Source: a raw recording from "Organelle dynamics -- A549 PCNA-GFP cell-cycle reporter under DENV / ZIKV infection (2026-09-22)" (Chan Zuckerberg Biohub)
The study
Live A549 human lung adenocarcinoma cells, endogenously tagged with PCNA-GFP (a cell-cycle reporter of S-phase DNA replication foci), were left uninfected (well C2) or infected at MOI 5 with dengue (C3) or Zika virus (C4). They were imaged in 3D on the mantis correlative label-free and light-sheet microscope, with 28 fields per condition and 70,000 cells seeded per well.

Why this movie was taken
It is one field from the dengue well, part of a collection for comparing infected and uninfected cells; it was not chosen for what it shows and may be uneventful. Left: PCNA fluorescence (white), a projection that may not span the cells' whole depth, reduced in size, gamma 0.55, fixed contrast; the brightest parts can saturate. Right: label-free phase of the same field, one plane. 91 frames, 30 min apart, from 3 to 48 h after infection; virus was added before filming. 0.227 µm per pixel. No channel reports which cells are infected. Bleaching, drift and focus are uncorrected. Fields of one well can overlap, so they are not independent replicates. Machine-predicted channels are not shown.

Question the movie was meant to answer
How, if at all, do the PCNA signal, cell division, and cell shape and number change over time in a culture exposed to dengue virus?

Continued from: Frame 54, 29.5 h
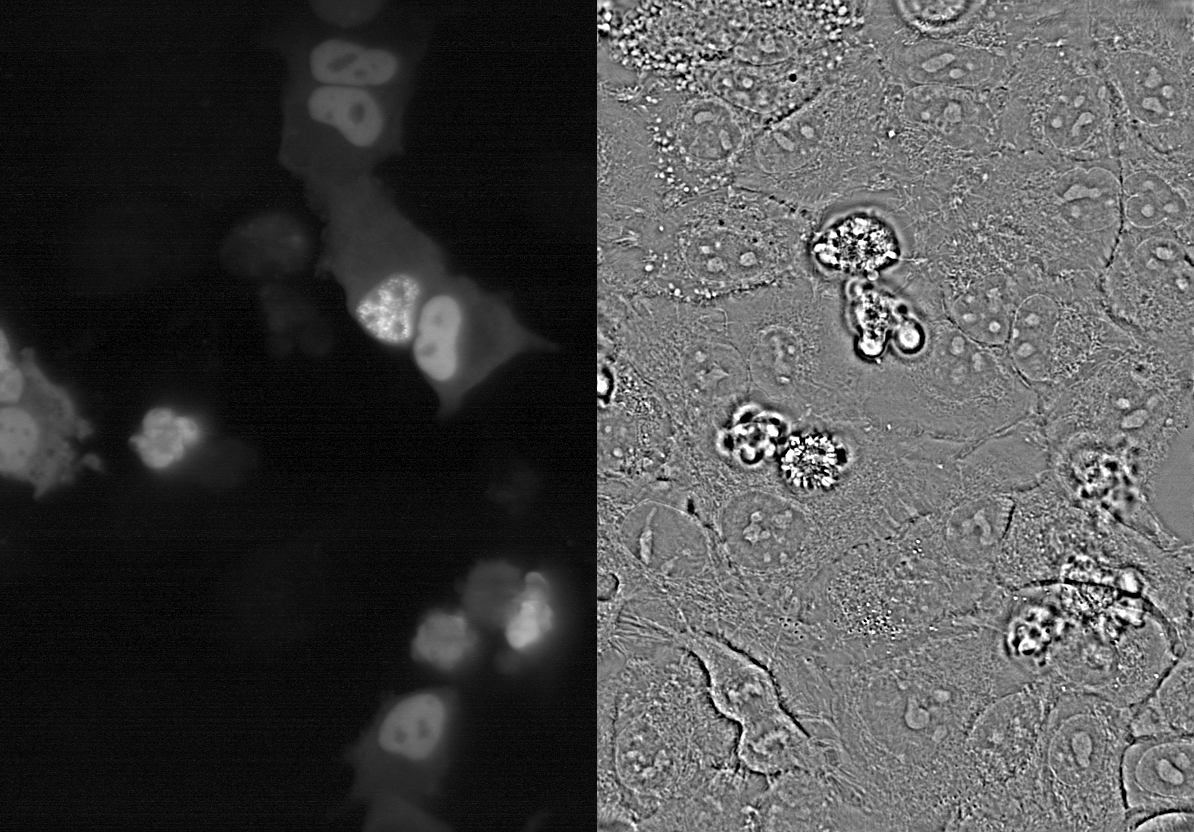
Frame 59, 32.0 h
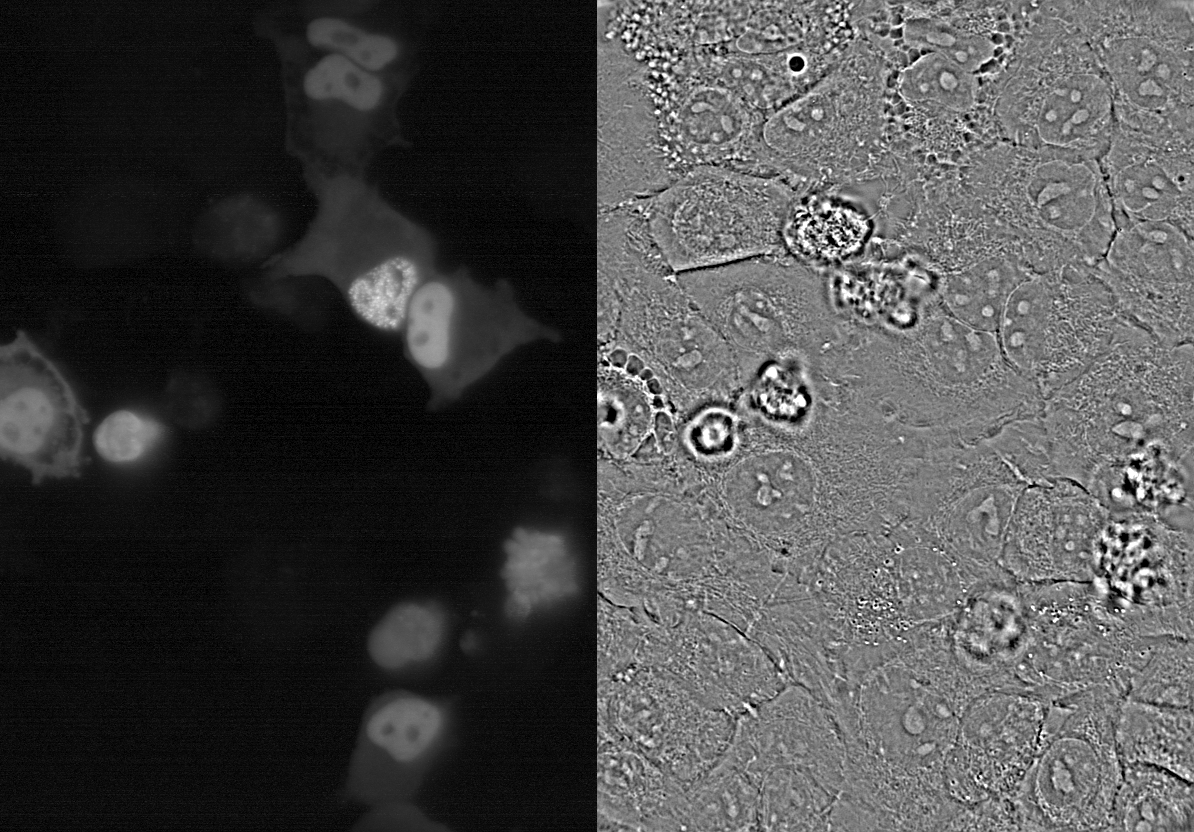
Two tagged regions develop cytoplasmic vacuoles: the surviving left sister, now at the left edge, and the upper pair. In both, large clear compartments appear beside intact nuclei by 30.5 h and remain at 32 h. Where PCNA fills the left sister's cytoplasm, they leave dark gaps, so they are probably membrane-bound and exclude the protein. Swollen endosomes, macropinosomes or dilated ER could produce them. Zika-infected cells can fill with ER-derived vacuoles before a paraptosis-like death (PMC6971992), but osmotic or imaging stress remains possible here.

The dying right-edge cell's bright lobes become blebs on the dimmer round body by 30 h, so both probably belong to one cell. Its ring-like bleb disappears by 31.5 h, leaving a ragged body. The dying lower daughter smooths, and the collapsed left sister rounds again; both retain PCNA.

The pinched island cell is followed by 30 h by two adjoining flat cells without a corpse, as expected after division. Its neighbour is rounded without a visible nucleus at 30 h, becomes a round pair at 30.5 h and flattens with nuclei by 31–31.5 h, a second division there. The central daughter still replicates after about 4.5 h, while its sister remains smooth.

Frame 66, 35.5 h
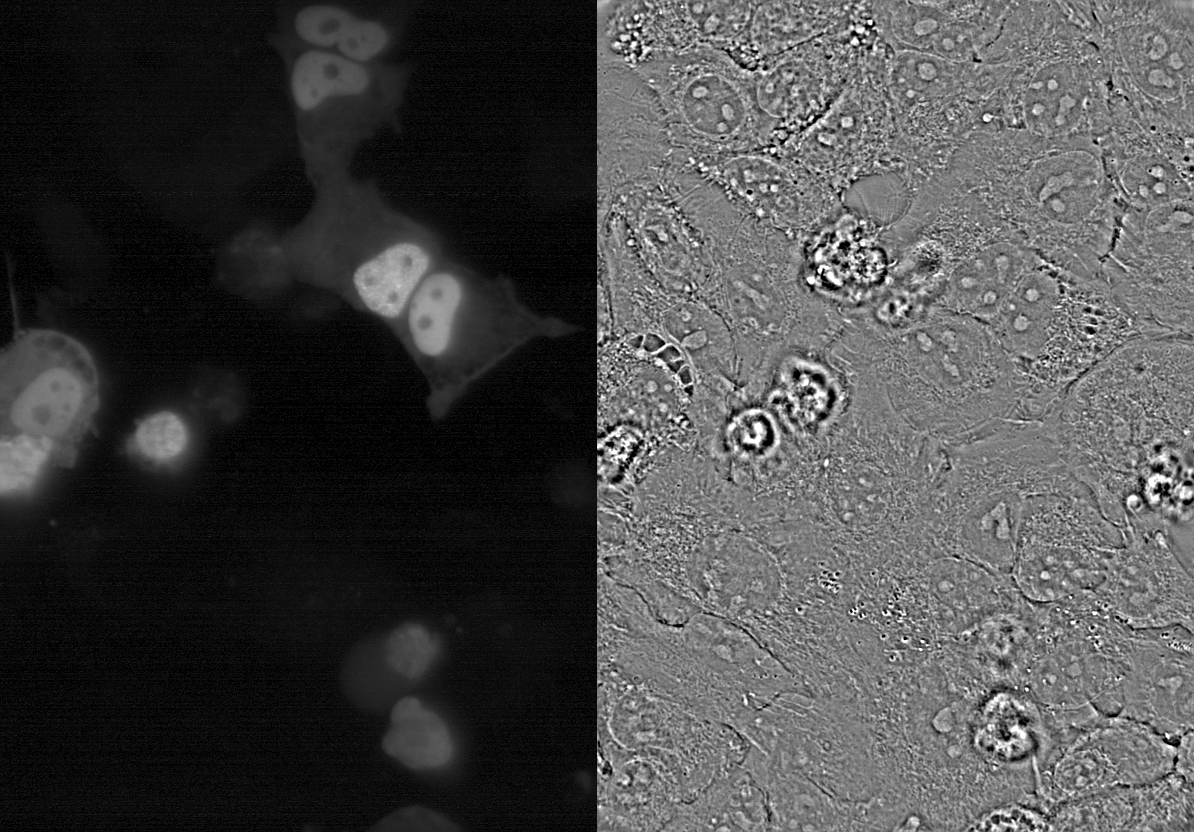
Death, division and a transient vacuolation run side by side. The surviving lower sister, flat with an intact nucleus at 32 h, has collapsed into a blebbed body by 32.5 h. Its PCNA loses nuclear confinement and no daughters form, favouring apoptosis-like contraction over mitosis. Both lower sisters have now collapsed, so the earlier contrast between siblings partly reflected timing. Meanwhile an untagged upper-left cell rounds by 32.5 h, splits by 33 h and has respread as two daughters by 34.5 h, so division still works quickly there.

The upper pair's vacuoles largely clear by 35.5 h, while similar PCNA-excluding compartments fill the replicating central daughter's cytoplasm at 34–35 h and then disappear. Such reversibility suggests macropinocytic, endosomal or osmotic swelling rather than a committed death step; the left-edge cell stays vacuolated.

That central daughter keeps its foci, fainter at 35.5 h, after about 8 h of S phase; it may be nearing completion, though focus could contribute. Its smooth sister shows no S-phase entry. None of this identifies infected cells.

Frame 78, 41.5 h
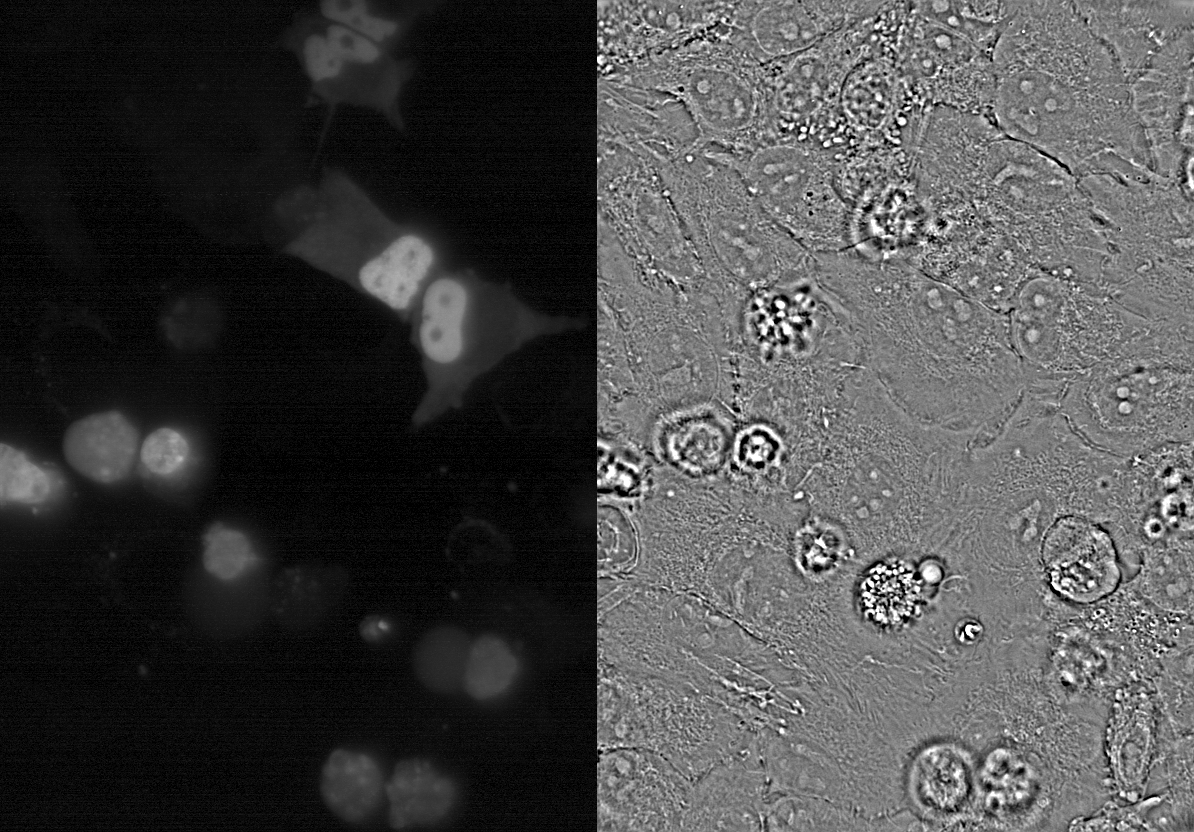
The vacuolated left sister dies abruptly. Its nucleus is intact at 36 h and gone by 36.5 h, with PCNA spread through a body covered in petal-like blebs. It then slowly smooths and swells into a sphere by 41.5 h, still holding PCNA, so its membrane is probably not fully ruptured. Vacuolation preceded this death by about 6 h but need not have caused it: similar compartments in the smooth central sister, plain at 36–39.5 h, have cleared by 41 h with its nucleus intact. At the bottom edge, one of the lowest pair is a blebbed, PCNA-filled body by 36 h, and two such bodies lie there by 40.5–41 h, so that pair has probably died too.

The replicating central daughter loses its foci by 36.5 h, as clamps unload after roughly 9 h of S phase. It then stays in apparent G2 for at least 5 h, twice the first-cycle norm, suggesting a delay; its sister still shows no S phase.

An untagged upper cell rounds by 39 h and is two daughters by 40.5 h, so mitosis still works. The upper tagged cells retract from the central pair, leaving a thin strand. Several dying bodies shift by 41.5 h, probably loosely attached. Infection status remains unknown.

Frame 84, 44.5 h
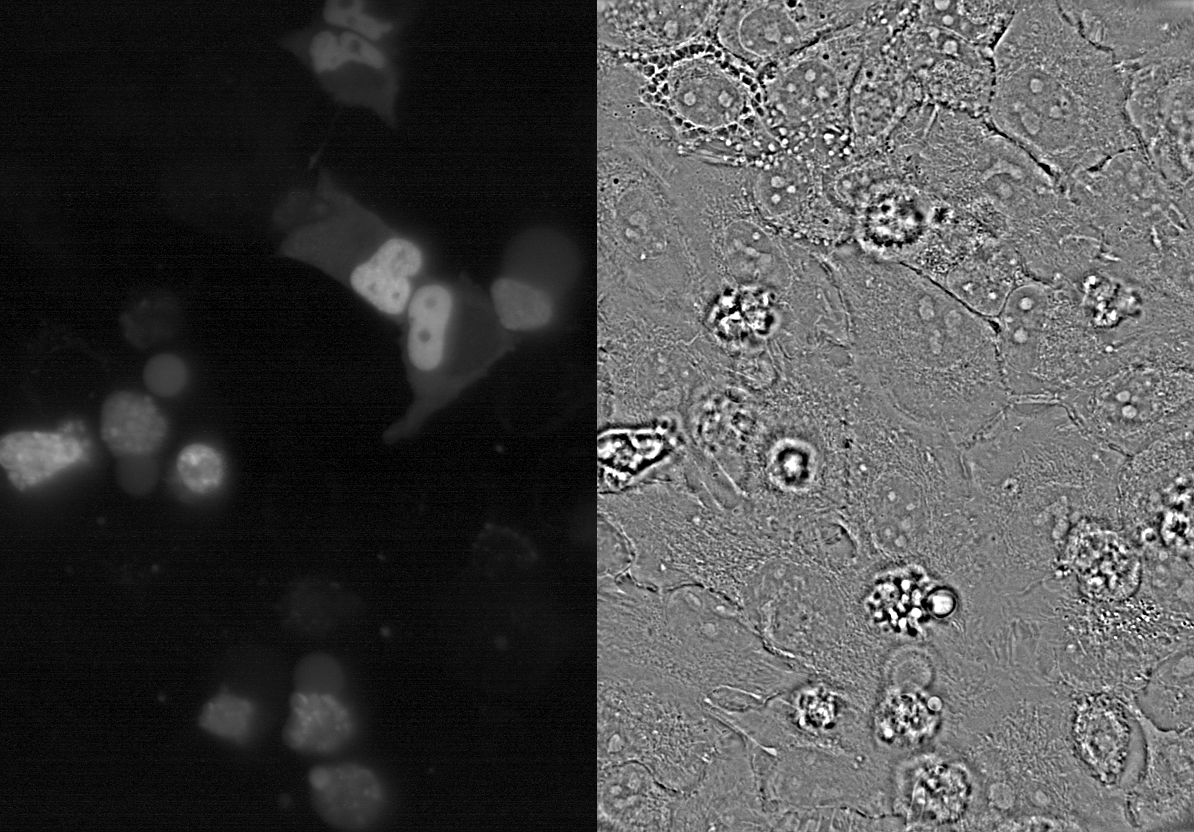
The dying cells move into a later, ballooning stage and lose their hold on the sheet. The swollen body on the left puts out one smooth, PCNA-filled bubble by 42.5 h and a second by 43.5 h as its main body shrinks; one of the lowest pair develops a similar bubble by 43 h. This fits plasma membrane lifting from a failing cortex, perhaps as secondary necrosis begins, though retained PCNA means these membranes still hold protein. The later-dying lower sister, already a corpse with a dim bubble, leaves its place by 43.5 h as a matching body appears beside the central pair. The first lower sister drops downward by 44 h, so these are probably drifting corpses rather than new deaths.

An untagged rounded cell at right turns coarse and granular without daughters, probably dying. An untagged upper-left cell gains a ring of perinuclear vacuoles by 43 h. The central daughter stays undivided after about 8 h of apparent G2, strengthening the case for delay; its sister still lacks foci. Infection status remains unknown.

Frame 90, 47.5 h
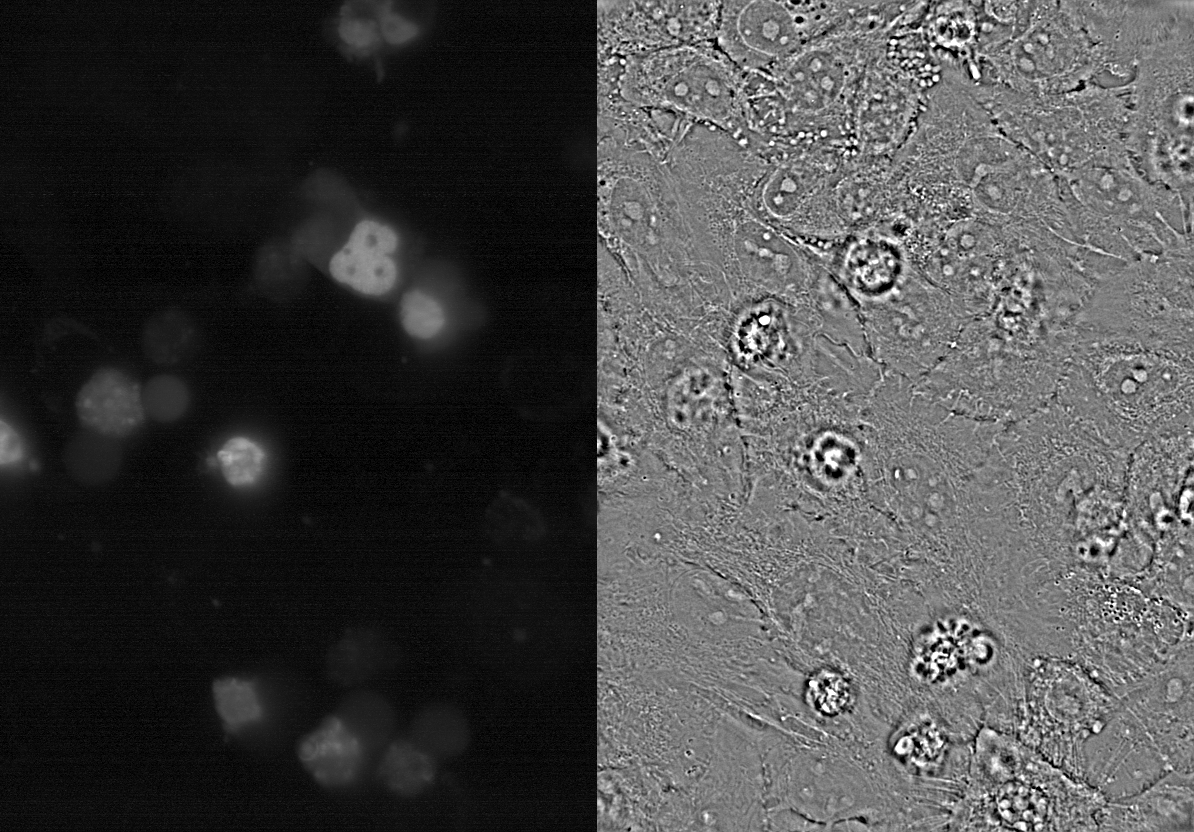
Death now reaches most of the remaining tagged cells. In the central pair, the sister that never re-entered S phase is still spread with an intact nucleus at 44.5 h. It pulls in its long process by 45 h and is a compact, bright body by 45.5 h, with a granular, blebbed form in phase. That speed, with no daughters, favours apoptosis-like contraction, and it shows that death does not require recent replication or a prolonged G2. The corpse beside it drifts away at the same time. The long-G2 sister keeps a smooth nucleus with nucleolar gaps, without division or foci, as its cytoplasm retracts; its apparent G2 now reaches about 11 h.

The upper tagged pair withdraws its tail by 47 h and is lobed and dense by 47.5 h, probably dying too. Earlier corpses still hold PCNA, and another of the lowest bodies balloons by about 46.5 h.

The vacuole ring in the upper-left untagged cell clears by 47 h while its nucleus persists, again showing reversibility. The untagged sheet stays largely continuous. The late deaths fit dengue damage, but without infection status the cause remains open.

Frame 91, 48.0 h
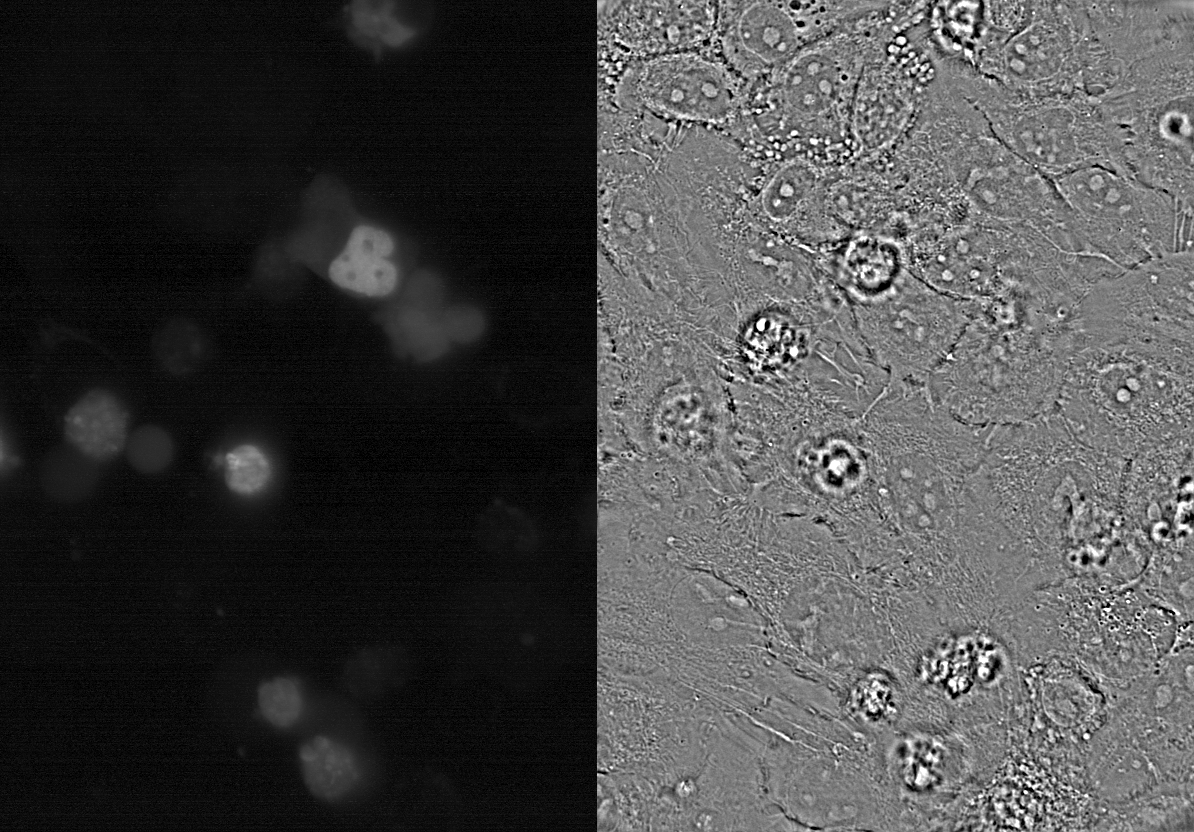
The dying body beside the central survivor enters a more disrupted stage. At 47.5 h its PCNA still formed a bright compact core with a dim halo; by 48 h it is spread more evenly through several swollen lobes. A failing nuclear barrier with protein flooding into blebs would explain this, though rotation of the loose corpse is possible. The lobed form and coarse phase texture argue against mitosis.

Its neighbour, the daughter in prolonged apparent G2, keeps a bright, smooth nucleus with nucleolar gaps after about 11.5 h. It is the clearest intact tagged nucleus left, neither replicating nor dividing. The left corpse swings round with its bubble attached and still holds PCNA, whereas one of the lowest bodies loses its signal, by drift or rupture.

The untagged sheet stays continuous, with clear nuclei. Over the film, early replication and division gave way to tagged-cell death from about 22 h. Uninfected fields filmed on the same schedule keep their tagged cells to 48 h, so light or tag alone is an unlikely cause and late dengue damage fits; without infection labels, this field cannot establish it.

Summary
PCNA clamps load onto DNA at replication forks, so the tagged protein forms foci in S phase, smooths in G2 and floods the cell when the nuclear envelope breaks down. At 3–10 h, most tagged A549 cells replicated, their fine foci coarsening toward late S. Six then spent about 2–3 h in G2 and divided between about 12.5 and 20.5 h. Most daughters re-imported PCNA around dark nucleoli. Untagged cells also divided, and the sheet closed most of its gaps by 17 h.

From about 22 h, tagged cells began collapsing into blebbed, apoptosis-like bodies, with some untagged cells. A left-edge nucleus with foci since about 8 h apparently died near 24 h without reaching G2. One cell paused in apparent G2 for nearly 18 h collapsed at 29.5 h. One central daughter re-entered S phase at 27.5 h, about 11 h after birth, and replicated for about 9 h, but then did not divide during 11.5 h of apparent G2; its sister, which never replicated, died at about 45 h. Vacuoles came and went in several cells from 30.5 h. Corpses ballooned or drifted. By 48 h one clearly intact tagged nucleus, that long-G2 daughter, remained within a largely continuous untagged sheet.

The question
The movie answers partly. Foci dominate the tagged cells at 7.5 h; by 17 h new daughters hold diffuse PCNA beside few late-S nuclei. At 32 h, replication coexists with rounded, blebbed corpses, and by 48 h dying bodies carry most of the remaining PCNA signal. Division did not stop everywhere: untagged cells divided near 25, 30, 33 and 40 h. Cell number probably rose while gaps filled, then death offset it, but I made no full count.

Comparison fields point to infection. In three uninfected fields on the same schedule, corpse-like bodies stay at 0–2 per frame and PCNA-lit area ends at 14–17% of the field, from 11–15%. Here such bodies reach 4–6 in most sampled frames after 24 h and PCNA-lit area falls from 9% to 2.5%; another dengue field behaves alike, and a Zika field declines later. This makes light or tag alone an unlikely cause and agrees with dengue triggering the unfolded-protein response in A549 cells by 24 h (PMC2045667). It is still one well per condition, with no infection label, so no single death can be assigned to dengue. Bleaching and drifting corpses also weaken intensity and number trends.

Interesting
First, tagged cells died out while most of the untagged sheet survived, although some untagged cells died too. Tagged cells persist in the uninfected fields, so the tag may add vulnerability to virus or replication stress rather than kill by itself. I am moderately sure of the difference but not its cause. Viral-antigen and cleaved-caspase staining would test it.

Second, first-cycle G2 usually lasted 2–3 h, yet one cell stayed in apparent G2 for nearly 18 h before collapsing and a second-cycle daughter for 11.5 h to the end. The first delay began by 11.5 h, before any visible damage. This suggests checkpoint delay from DNA damage or stress. Confidence is moderate for the delays, low for a viral cause. γH2AX and phospho-CDK1 staining, plus ATR or WEE1 inhibition, would test it.

Third, PCNA-excluding vacuoles cleared in several living cells, so they probably reflect macropinocytic, endosomal or osmotic swelling rather than committed death, unlike the ER-derived vacuoles that end in death in Zika-infected cells (PMC6971992). I am fairly sure of the reversibility and unsure of the origin. Dextran uptake, endosome and ER markers, and dsRNA staining could distinguish these sources and link them to infection.

